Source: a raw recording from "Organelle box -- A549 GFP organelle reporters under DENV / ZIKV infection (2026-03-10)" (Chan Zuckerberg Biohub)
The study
Live A549 human lung adenocarcinoma cells, each well carrying one GFP-tagged organelle marker, were imaged in 3D every 6 h on a spinning-disk confocal, in two uninfected wells, a Dengue-virus well and a Zika-virus well.

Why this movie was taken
It is one of 15 fields of the Zika-virus well D3 with the ACTB marker, part of a systematic collection and not chosen for what it shows; it may be uneventful. Left: GFP-tagged ACTB (actin cytoskeleton marker), a maximum projection that may not span the cells' whole depth, gamma 0.7, brightest parts may saturate. Right: label-free phase reconstructed from brightfield, one plane. Four frames, at 0, 6, 12 and 18 h after the first frame; filming began a few hours after virus was added (exact delay and dose not given). 0.353 µm per pixel. No channel reports which cells are infected. Cells can move, divide or detach unseen between frames. Contrast is fixed across the set; bleaching, drift and focus are uncorrected. Fields of one well may overlap and are not independent replicates.

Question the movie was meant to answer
Do GFP-ACTB distribution and brightness, cell shape or cell number change over 18 h in a Zika-virus-exposed well, and do any changes differ from those in uninfected wells?

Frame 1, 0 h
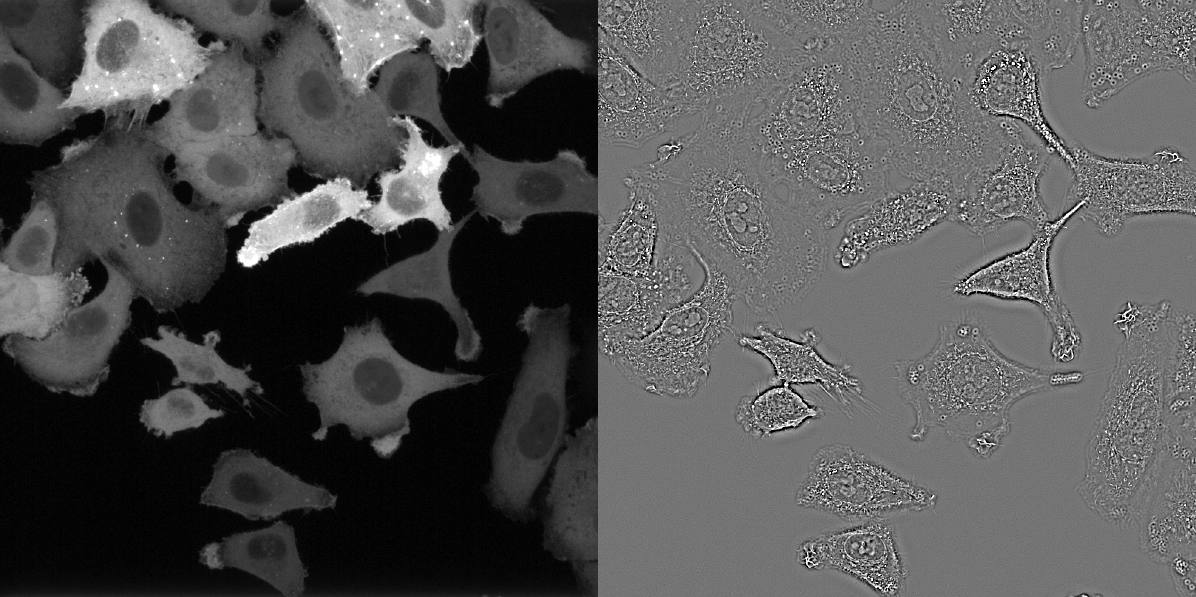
These are A549 lung carcinoma cells, which attach, spread and crawl by turning over actin. Monomers add to filaments at the edge to push out lamellipodia and filopodia, while cortical actin and myosin hold tension and retract the rear. GFP-ACTB reports both the monomer pool and filaments, so the diffuse cytoplasmic glow is probably largely unpolymerised actin. Nuclei are dimmer, consistent with the known export of actin from the nucleus.

Zika virus is known to enter by endocytosis and replicate on ER membranes, and in other work it reorganises the cytoskeleton around its replication sites. The experiment asks whether actin, cell shape or cell number shifts over 18 h, but nothing here identifies infected cells.

Hours after virus addition, the population looks mostly attached and spread. Broad cells adjoin one another in a patch, while others sit alone with tapered tails, ruffled ends or fine retraction fibres, suggesting motility. Two small neighbours could be recent daughters or partly retracted cells. GFP-ACTB level differs greatly between cells, probably through unequal expression. The brightest elongated cell has a spiky cortex and an intense knob at one end, and several cells carry puncta, either actin patches or fusion-protein aggregates. With no earlier frame, none of this can be assigned to virus.

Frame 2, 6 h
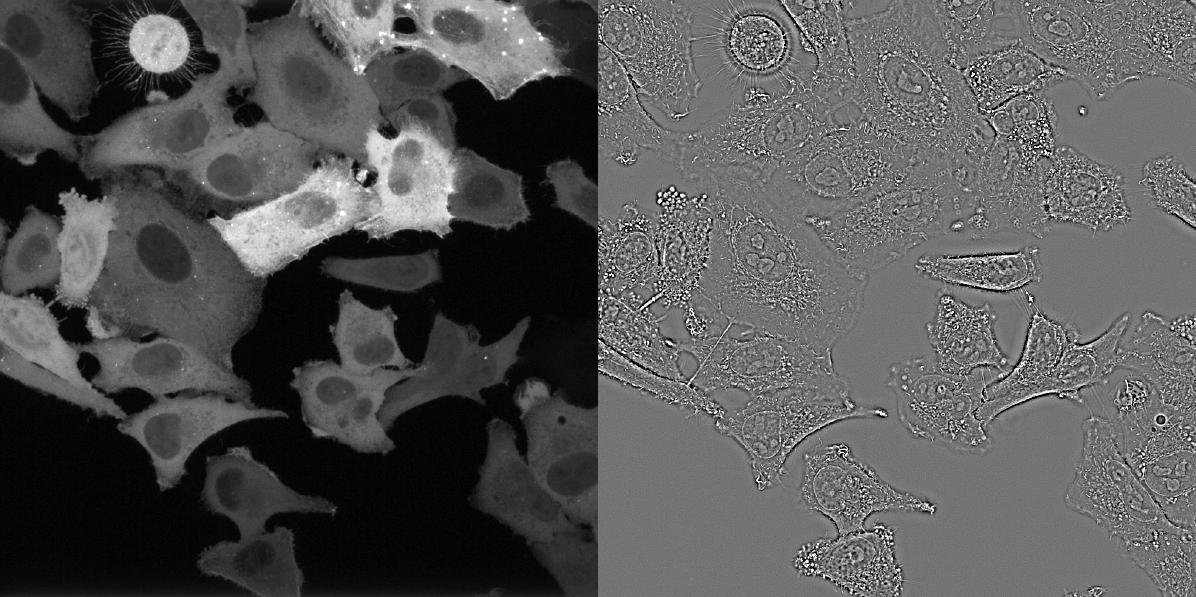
Over six hours the cells keep remodelling actin and spreading, with no sign of collective collapse. The brightest elongated cell has lost its spiky cortex and intense terminal knob and flattened into a broad sheet against its neighbours, roughly doubling its footprint. The knob was therefore probably a transient contractile or ruffled end, not a stable aggregate. Its bright neighbour has spread too, and that cell's rounded nucleus is now pinched into a dumbbell. The large dim cell beside them keeps its broad shape and smooth oval nucleus.

Near where the bright, punctate cell lay, one cell has rounded up, its margin withdrawn to leave radial actin-containing retraction fibres anchored to the substrate. With a smooth outline and no distinct nucleus, it is probably in mitosis, when cortical actomyosin tension rounds cells; early death or virus-induced detachment remains possible.

Elsewhere cells have rearranged, and the lone spread cell's place is now held by a small cluster. Two of its members match the lone cell's GFP-ACTB level and could be its daughters; one has a main nucleus plus smaller nuclear bodies, as after a faulty division. The dimmer members more likely crawled in. Most nuclei remain smooth ovals, and nothing ties these changes to Zika.

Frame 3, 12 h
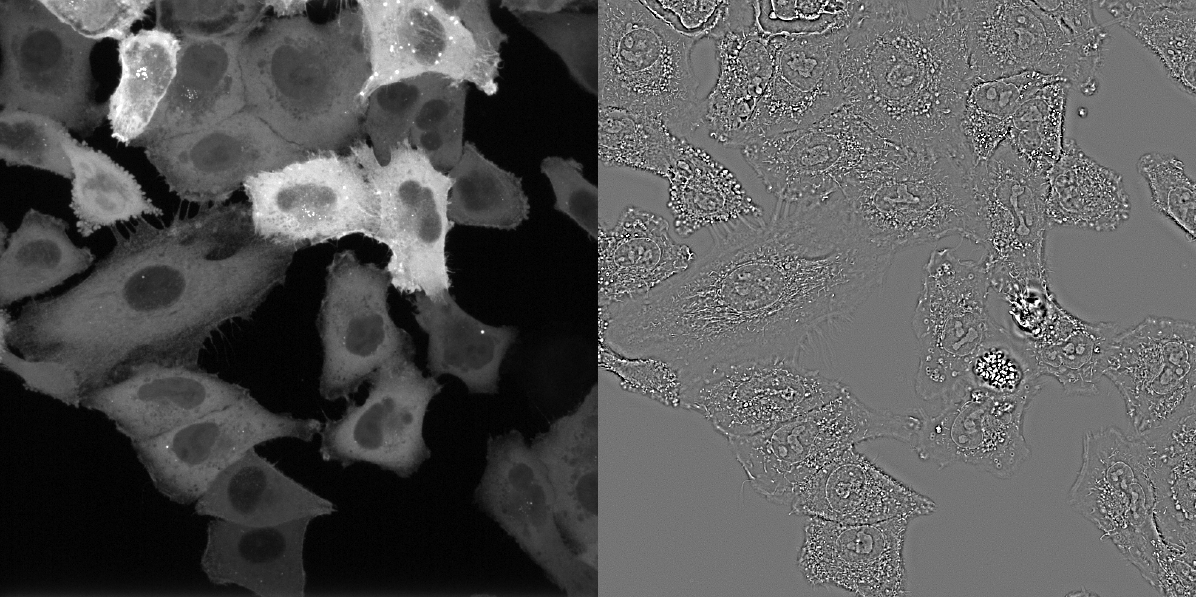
Nuclear shape is now changing across the field, and the first plausible deaths appear. Roughly half the nuclei that can be outlined are lobed, saddle-shaped or notched, where most were smooth ovals at 6 h. Several notches hold granular cytoplasm, and in some cells, bright and dim, a tight cluster of GFP-ACTB puncta sits there. In other work Zika replication vesicles gather on one side of the nucleus at the microtubule-organising centre in A549 cells (PMC13288479), so viral compartments might be pressing on these nuclei. Cancer-cell lobing or crowding could contribute, and infection is not reported here.

The large dim cell has stretched to about 110 µm and covers more ground, its nucleus still smooth. Retraction fibres along its flanks and thin bridges to neighbours suggest contractile tension against persistent adhesions. The two brightest cells stay joined. The rounded cell is gone, and a narrow bright cell with a sharp actin edge lies nearby, perhaps that cell or a daughter respreading; division went unseen. Folded ruffles at cell ends, common at 0 h, are scarce.

The isolated spindle-shaped cell is no longer recognisable. Below its former position, around the place of the dim cluster cells, two dense granular bodies show in phase with no matching GFP-ACTB signal. They are probably dead cells that leaked actin, though they could lie above the projected depth.

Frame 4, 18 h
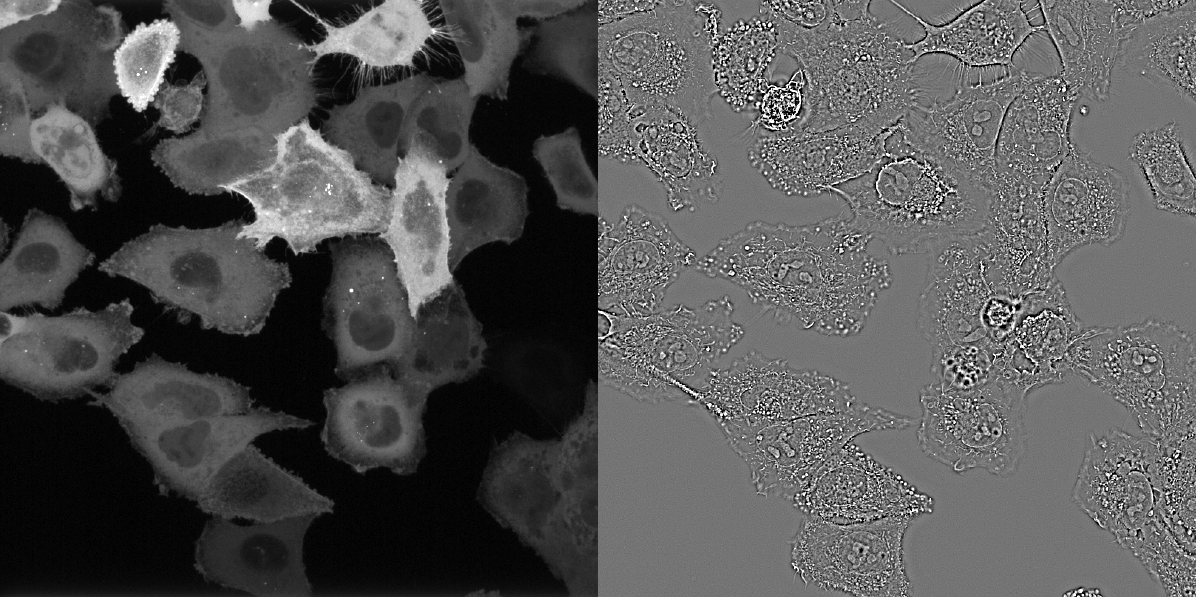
Contraction, spreading and probably division rearrange the cells without a general loss of actin, while nuclear deformation persists. Where the large dim cell lay, a shorter cell with a knobbly edge sits free of its former bridges. Its nucleus is about a third smaller, and a cell of similar GFP-ACTB level has appeared beside it, the two together carrying about as much signal as the large cell had. An unseen division therefore fits better than simple release of adhesions, although the second cell could have crawled in.

The upper bright cell has pulled in its body, leaving a dense fringe of actin-containing retraction fibres. One of the joined bright pair has spread into an angular sheet with spiky corners while its partner has narrowed. Many cells now have beaded, bleb-like edges in place of the folded ruffles of 0 h, suggesting weaker protrusion.

Beside the compact bright cell, a small round cell has appeared, with patchy cortical GFP-ACTB and dense granules in phase. It is probably dying, though its retained actin suggests it has not fully lysed. The two earlier dense bodies persist but look less compact, and the dim cell next to them has gained large actin-excluding vacuoles, a likely sign of stress.

About half the outlined nuclei are still lobed or notched, one clearly kidney-shaped, as a perinuclear viral compartment might cause; without an infection marker this remains a suggestion.

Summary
A549 cells keep their shape through a balance: actin polymerisation extends the edges, while actomyosin contraction and adhesion hold or retract them. Through 18 h these cells continually shifted that balance without collapsing together. From 0 to 6 h, the brightest elongated cell lost its spiky cortex and terminal knob and flattened beside its neighbour. At 6 h another cell had rounded up on radial retraction fibres, probably for mitosis, though its division was not seen. By 12 h the large dim cell had stretched into a larger, tethered form; by 18 h a cell of less than half its area, with a smaller nucleus, lay there beside a similar new cell, best explained by an unseen division. An upper bright cell had also contracted, leaving a fringe of actin-containing fibres. The most widespread change was in the nuclei: nearly all smooth ovals at 0 h, and about half lobed or notched at 12 and 18 h, some with puncta and granular cytoplasm in the notch. Folded edge ruffles became scarce and beaded edges common. Two dense bodies, probably dead cells, appeared by 12 h, and a small granular, probably dying cell by 18 h.

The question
This movie answers the question partly. GFP-ACTB distribution and cell shape clearly change in individual cells: compare 0 with 6 h for the bright pair, and 12 with 18 h for the large dim cell and upper bright cell. The typical GFP-ACTB level in cell-covered area hardly changes, but saturation, bleaching and focus prevent a firm brightness measurement. Cells cover about 50% of the field at 0 h and 55 to 59% later; cells enter, leave, overlap and perhaps divide between frames, so net cell number is uncertain. There is no mass loss, only a few probable deaths. In three uninfected fields of the same experiment, cells also spread, retract and round up for division, so those changes are not specific to the virus well. Three differences are suggestive. By a crude outline, non-oval nuclei stay a minority in the uninfected fields (about a fifth at 0 h, a quarter at 18 h), but reach about half here and two thirds in two other Zika fields, which began at about a third. Folded ruffles persist at 18 h in the uninfected fields, and dense granular bodies like those here were seen in the Zika fields but not in them. With one Zika well, few fields and no infection marker, this is association, not proof.

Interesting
1. The lower pair of cells is separate at 0 h, joined by a narrow bridge at 6 h, and shares a broad boundary at 12 and 18 h, with a small slit reopening at 18 h. This suggests a cell–cell adhesion that forms and is then pulled. I am confident of the contact, but not of its molecular basis. Frequent imaging with E-cadherin labelling, with and without cadherin blockade, would test it.

2. The dense bodies lacking matching GFP-ACTB lie against living cells and look less compact at 18 h than at 12 h. Neighbours might be engulfing them, but fragmentation or focus could explain this; confidence is low. Annexin V, a pH-sensitive corpse label and 3D imaging every few minutes would distinguish these.

3. Nuclei become lobed or kidney-shaped around granular, sometimes punctate cytoplasm, and one cell with a notched nucleus has brighter GFP-ACTB around it at 18 h. In other work Zika replication vesicles cluster at the microtubule-organising centre in A549 cells, within cages of microtubules and vimentin (PMC13288479), so such a compartment could indent nuclei and displace actin. Crowding, thickness and ordinary cancer-cell lobing are alternatives; I am confident of the shape change, and moderately of a link to the virus well. Staining for double-stranded RNA or Zika NS3, tubulin, phalloidin and lamin in matched infected and control wells would test it.

